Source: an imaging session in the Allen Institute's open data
# In a resting mouse, visual cortex rebounds after a picture ends

This mouse was supposed to lick when a picture changed. It did so once in 338 chances. Instead it divided the hour between sitting motionless and running hard, while the same eight pictures kept flashing. The failed task became a natural experiment on one patch of primary visual cortex in two states.

During running, the neurons answered each flash once. During stillness they answered, fell quiet, and then often surged back together a third of a second after the picture had gone. That rebound said little about the picture. It looked like something the circuit also does by itself in front of a blank screen. The same patch held two other surprises: a thin band of cells whose responses rose about 30 ms ahead of those above it, and a layer 1 in which four cells in ten grew more active when a picture failed to come.

## The circuit and the experiment

Signals from the eye pass through the thalamus and enter visual cortex mainly in layer 4 and the bottom of layer 3. They then spread through the densely packed neurons of layers 2 and 3. Above these lies layer 1, whose few neurons are inhibitory and sit among the upper dendrites of deeper cells.

The mouse was a five-month-old male whose neurons, excitatory and inhibitory alike, carried the fast-rising calcium indicator jGCaMP8s, concentrated in their cell bodies. A two-photon microscope followed 1,473 neurons in eight stacked planes, 400 µm wide and 39 to 305 µm deep. Each cell was sampled 9.5 times a second. Because pairs of planes took turns, the population as a whole was seen 38 times a second. A light sensor on the screen confirmed the picture times.

A natural picture appeared for about 250 ms every 750 ms, with grey in between. It typically repeated about twelve times before another replaced it. There were 343 changes, and 166 flashes were skipped without warning. Five minutes of blank grey came before and after the task, and a film ended the session. At this stage of the protocol the pictures are a second set, normally already seen on an earlier day.

The mouse sat still for 54% of the flashes and ran for 40%, mostly in two long periods, at a median of 38 cm/s. It did not lick after any of five free rewards, and it did not slow down when the picture changed. What follows therefore describes an animal that was exposed to the task without performing it.

## Stillness adds a rebound to the response

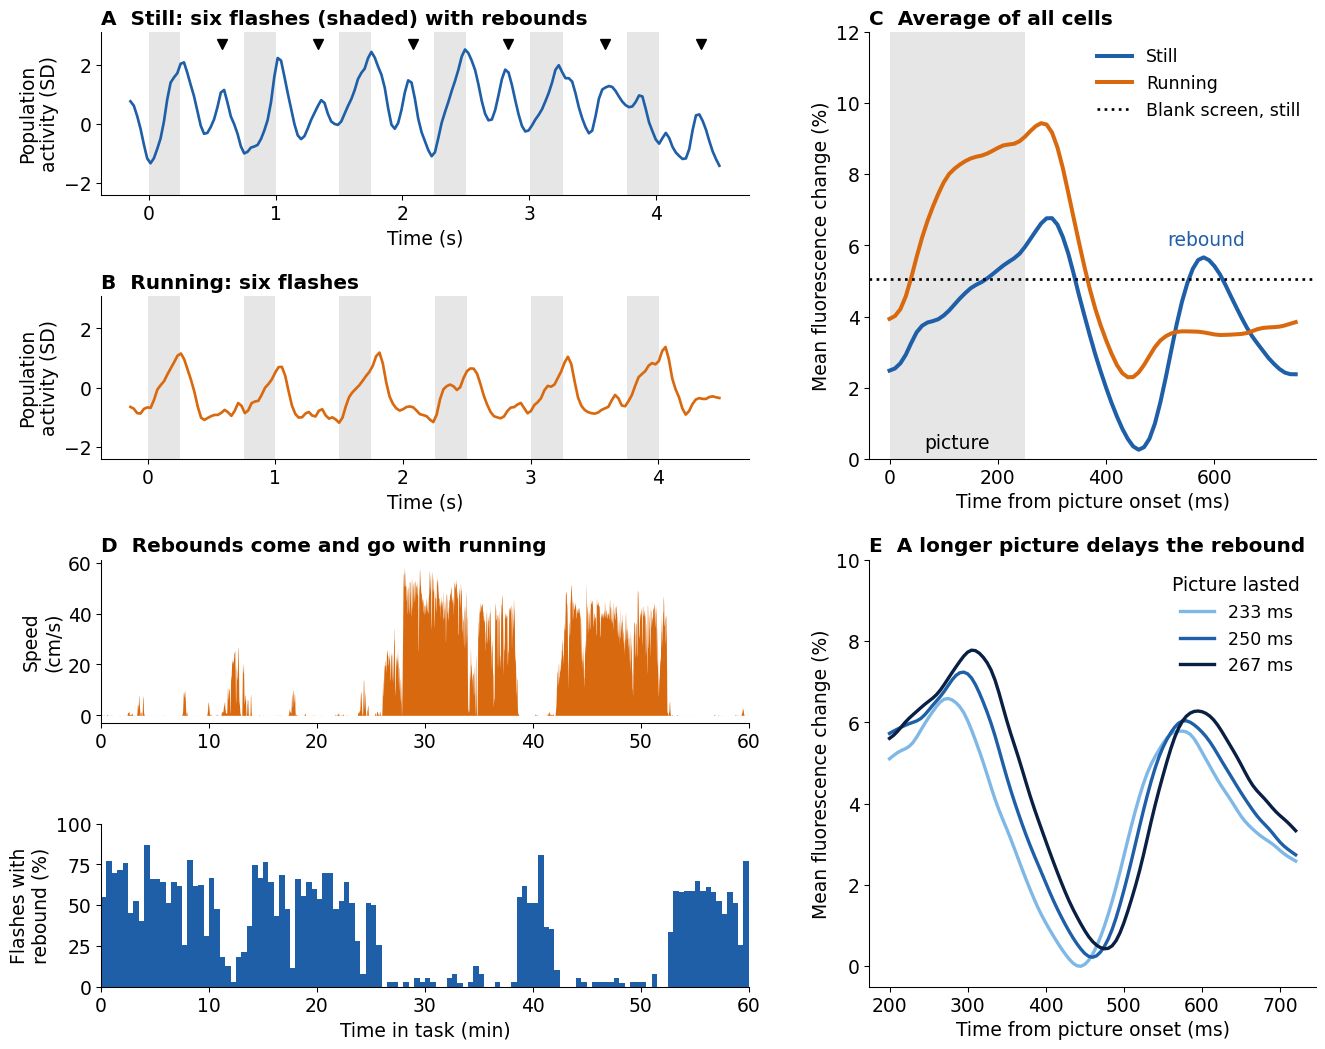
In both states, population activity fell steeply after the picture disappeared and reached a low about 450 ms after picture onset. In the running mouse it then settled at a steady level. In the still mouse it fell lower and shot back up, peaking 580 ms after onset, or 330 ms after the screen had returned to grey. This rebound is plain on single flashes (triangles in panel A). It was punctual, with half of all peaks falling between 560 and 600 ms.

The end of the picture set its clock. Three flashes in ten happened to last one screen refresh more or less than usual. When the picture stayed for 267 ms instead of 233 ms, the lull came 30 ms later and the rebound 27 ms later (panel E).

A rebound followed 59% of 2,525 flashes in stillness and 2.6% of 1,867 flashes during running. The running figure is no more than background, because the same criterion is met 2.5% of the time on a blank screen. All eight pictures produced rebounds, on 51 to 66% of their still showings. Only one of 87 skipped flashes in stillness was followed by one, so the rebound needs a real picture to set it off.

The rebound rose nearly as high as the picture response, but it stood out mainly because of the lulls around it. Averaged over still flashes, fluorescence sank to 0.3% above baseline and peaked at 5.7%, only just past the 5.1% kept up before a blank screen (panel C). Clear rebounds reached 7.3%.

The event was widely shared. It appeared at every depth and, averaged over flashes, was detectable in 78% of cells, while fewer than 1% moved the opposite way. In any one rebound only about a tenth of cells gave a detectable spike, though calcium imaging misses many. Its size from flash to flash was almost identical in the two halves of the field (correlation 0.93). Brain movement is an unlikely cause, since the wheel was at rest and movement should dim some cells while brightening others. Stray light from surrounding tissue may inflate the count, but 49% of cells kept the rebound when that light was subtracted in full.

Rebounds vanished and returned with each long bout of running (panel D), which rules out slow drift. Yet the controlling factor seems to be broader than running. Within 2 s of the last movement, rebounds followed about 35% of flashes, and they needed about 10 s of rest to recover to 66%. They slipped to about 50% in the period 2 to 5 s before the mouse set off, and to about 20% in the last 2 s. They were also down to 27% when it licked without running. This is the time course expected of arousal, although no pupil measurement was available to confirm it.

Other work has found a rhythm of about 5 Hz that familiar stimuli trigger in mouse visual cortex (J Neurosci 2021, PMC8018737). That paper describes it as stronger in immobile mice but still present during movement, so the near-complete shutdown here is notable. Visual thalamic neurons are known to fire bursts most when the pupil is smallest (PLoS Biol 2024, PMC11093384). My guess is that the end of the picture briefly silences the loop between thalamus and cortex, and that at low arousal the thalamic cells escape from the silence with a burst. The thalamus was not recorded, and a purely cortical origin remains possible.

## The rebound resembles the circuit's own activity

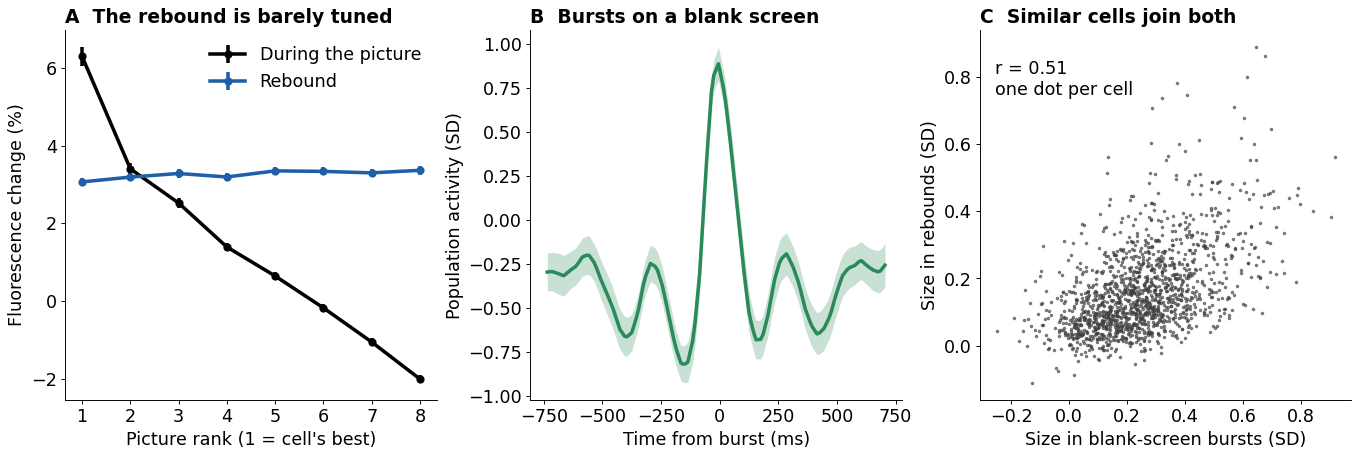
An echo might be useful as a brief memory of the picture. This one is poorly suited to that job. During the flash, the average cell's fluorescence rose by 6.3% for its best picture and fell by 2.0% for its worst, with the ranking taken from separate trials. Its rebounds after those same pictures were 3.1% and 3.4% (panel A). Picture identity accounted for 62% of the repeatable pattern across cells during the flash, and for 6% during the rebound. Spiking inferred from the calcium signal narrowed the contrast to 46% against 13%.

A weak trace did survive. A readout of all cells named the picture from 37% of rebounds, where chance is 12.5%, but it did as well at the same moment during running, without a rebound.

Similar bursts arose with no picture at all. In 8.4 minutes of stillness before a blank screen, the population produced 68 large ones, each flanked by lulls (panel B). Some came in short trains, about 0.28 s apart. Picking bursts by their shape favours such lulls and spacing, but the blank period after the task also had a small excess of activity near 3.5 Hz when no bursts were picked. The blank period before the task had no clear peak.

Cells that joined spontaneous bursts strongly also joined rebounds strongly, with a correlation of 0.51 across cells (panel C). The match between spontaneous bursts and picture responses during running was only 0.18. The resemblance held after allowing for each cell's size, brightness and signal quality. Sudden spontaneous dips were at least as common as bursts and matched the rebound just as well, so these are cells that follow the population's fast swings in both directions.

The picture thus seems to set the time of an event whose participants are chosen by the circuit. The event is usually a single beat. When the following flash happened to be skipped, at most about a quarter of rebounds went on to a second burst.

## One showing adapts the response, and running lifts it

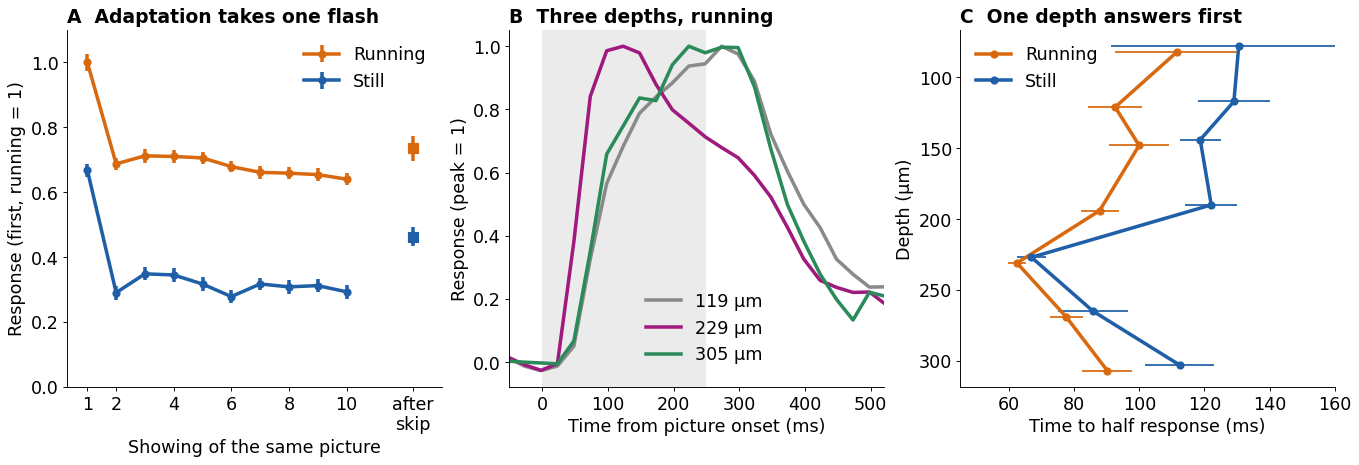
Most cells distinguished the pictures, though usually weakly on any single flash. Among the 1,140 that were both driven and selective, the response to a favourite picture dropped between its first and second showings and then changed little (panel A). Later repeats evoked 66% of the first response during running and 44% during stillness. Across all neurons, 36% responded reliably more to a new picture than to its repeats, and 0.3% did the reverse. The preference for change therefore needs no licking and no reward.

Running multiplied the first response by 1.5 and the repeated response by 2.2. The boost was selective: running doubled inferred spiking to repeats of a cell's best picture but raised it only about a fifth for its worst. A skipped flash allowed partial recovery, raising the next response by 56% in stillness and by 12% during running. Inferred spiking also showed less adaptation during running, with a smaller gap: repeats kept 58% of the first response, against 48% at rest.

The adaptation was specific to the picture. A cell's response to its newly arrived favourite stayed within about 7% of its usual size whether the preceding picture had been its second best or its worst. That argues against simple tiring of the cell. Weakening of the particular inputs just used is the more probable mechanism.

The resting cortex still represented the pictures well. A readout of all cells named the picture on over 99% of held-out flashes in either state. Running mattered when cells were few: random sets of 50 scored 85% during running and 65% in stillness.

It is tempting to blame the rebound for the weaker resting responses, since it comes just before the next flash. It can explain only a small part. Inferred spiking was about 15% lower after a rebound, or 8% when rebounds were judged by their rise alone. Fifty cells named the next picture equally well after a rebound (65%) and without one (64%). Rebounds and weak responses are probably, in the main, two products of the same state.

## A thin band of cells responds first

Response speed did not change smoothly with depth (panels B and C above). Among 411 strongly driven cells, those at 229 µm reached half their response in a median of 62 ms during running. Cells between 119 and 192 µm needed 88 to 100 ms. Deeper cells were slower again, taking 77 ms at 267 µm and 90 ms at 305 µm. The early cells were also more transient. Two thirds of those at 229 µm peaked within 150 ms, against about a quarter at 119 µm, where the average response kept growing until the picture ended.

The order of scanning cannot explain this, because the 119 and 229 µm planes were recorded at the same instants. The lead appeared in both halves of the running data. It was 31 ms after allowing for preferred picture, cell size and response strength. Much of it came from a steeper rise, since the responses began only about 10 ms apart.

The early band was also little affected by state. In stillness it took 67 ms, only 5 ms longer, while the cells between 119 and 192 µm slowed to between 119 and 129 ms.

A plausible reading is that the cells near 229 µm receive direct thalamic input, which arrives on time in either state. The cells above would depend more on excitation building up within cortex, which running hastens. This is a guess. The band is shallower than layer 4 is usually placed, it rests on a single plane, and no marker identified the layers.

## Layer 1 is rich in cells that rise when pictures stop

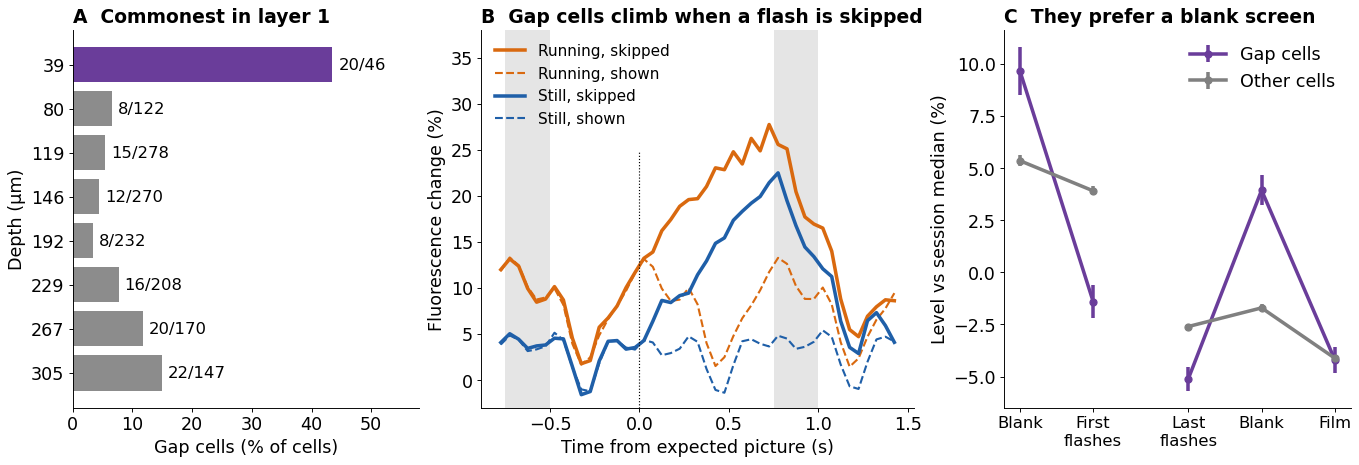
When a flash was skipped, most neurons simply lacked their usual response. But 121 cells, 8% of the total, climbed above the levels they had reached during and after the preceding picture. I call them gap cells. None met this standard when ordinary flashes were substituted for skipped ones, and every cell picked from half of the skips also rose in the other half.

They were distributed very unevenly. In layer 1, at 39 µm, 20 of 46 cells were gap cells (43%). The share was 5% between 80 and 229 µm and 13% in the two deepest planes. The layer 1 signal came from the cell bodies, which brightened about twenty times more than the tissue around them. Gap cells were just as common among layer 1 cells that had no counterpart beneath them in the simultaneously scanned deep plane.

These cells look at first like detectors of a broken expectation. Their timing suggests something simpler. During running they began to climb in every ordinary grey interval, and each picture cut the climb short. When the picture was skipped, the climb just continued, with no step at the expected moment (panel B). In stillness it paused after the rebound and then resumed.

Gap cells also preferred long stretches of blank screen (panel C). With the mouse at rest, 94% were more active in the blank period before the task than in the first five minutes of flashes. After the task, 87% were more active than in the last five minutes of flashes. The corresponding figures for other cells were 55% and 50%. Gap cells are therefore probably held down by pictures and released by their absence.

Release to a fixed resting level is not quite the whole story. Late in the session, gap cells ended a skipped flash about six percentage points of fluorescence above their level on the subsequent blank screen. An overshoot after inhibition could do this, and so could a real expectation signal.

In other work, inhibitory VIP neurons are suppressed by familiar pictures and ramp up during omissions (eLife 2020, PMC7043888). Electrical recordings likewise find that visual cortical ramps run through the expected moment without interruption (Nitzan and Buzsáki, Sci Adv 2025, PMC12094227). Some deeper gap cells here may be VIP cells, and 94% of them were more active during running. The layer 1 gap cells differed: running raised their activity by a median of only 0.06 standard deviations, against 0.40 for the deeper ones. They may be another type, such as the NDNF neurons that inhibit the upper dendrites of pyramidal cells in auditory cortex (Neuron 2018, PMC6226614). If so, inhibition of those dendrites would grow whenever the scene goes blank. No cell's molecular identity was available here.

## Neighbours share fluctuations more than preferences

Nearby cells were no more alike in their picture preferences than distant ones. Within a plane, the correlation between two cells' responses to the eight pictures averaged 0.22 at separations of 15 to 30 µm and 0.21 at 150 to 250 µm. Much of even this similarity was shared background light, since full subtraction left about 0.07 at either distance. Only touching cells were clearly more alike, and their light can mix. Cells stacked in different planes gave no sign of columns.

Spontaneous activity did depend on distance, gently. On the blank screen, the correlation between cells fell from 0.079 at 15 to 30 µm to 0.059 beyond 250 µm. It was 0.061 for cells close in the horizontal plane but more than 70 µm apart in depth. Full background subtraction more than halved these values and kept their order.

Function mattered at least as much as distance. Pairs in different planes with closely matching preferences had a spontaneous correlation of 0.069, against 0.038 for pairs with opposite preferences. The relation was weak across individual pairs (correlation 0.12) but exceeded every shuffle. It was as strong before the task as after it, so this hour of viewing did not create it. Gap cells kept company too: those in layer 1 were more correlated with deeper gap cells (0.075) than with other deeper cells (0.042). Standing connections or shared inputs among cells with similar jobs are the likely cause.

## What one session can say

These observations come from one patch of cortex in one mouse, and calcium is an indirect, slightly delayed measure of spiking. Because the mouse never engaged, the session cannot say whether rebounds would occur in an animal sitting still and attending.

It does show that the grey interval between pictures is far from empty. In the same half second, a minority of cells begins to climb, and the population as a whole falls quiet and, if the animal is at rest, often swings back in a single beat timed by the picture's end.

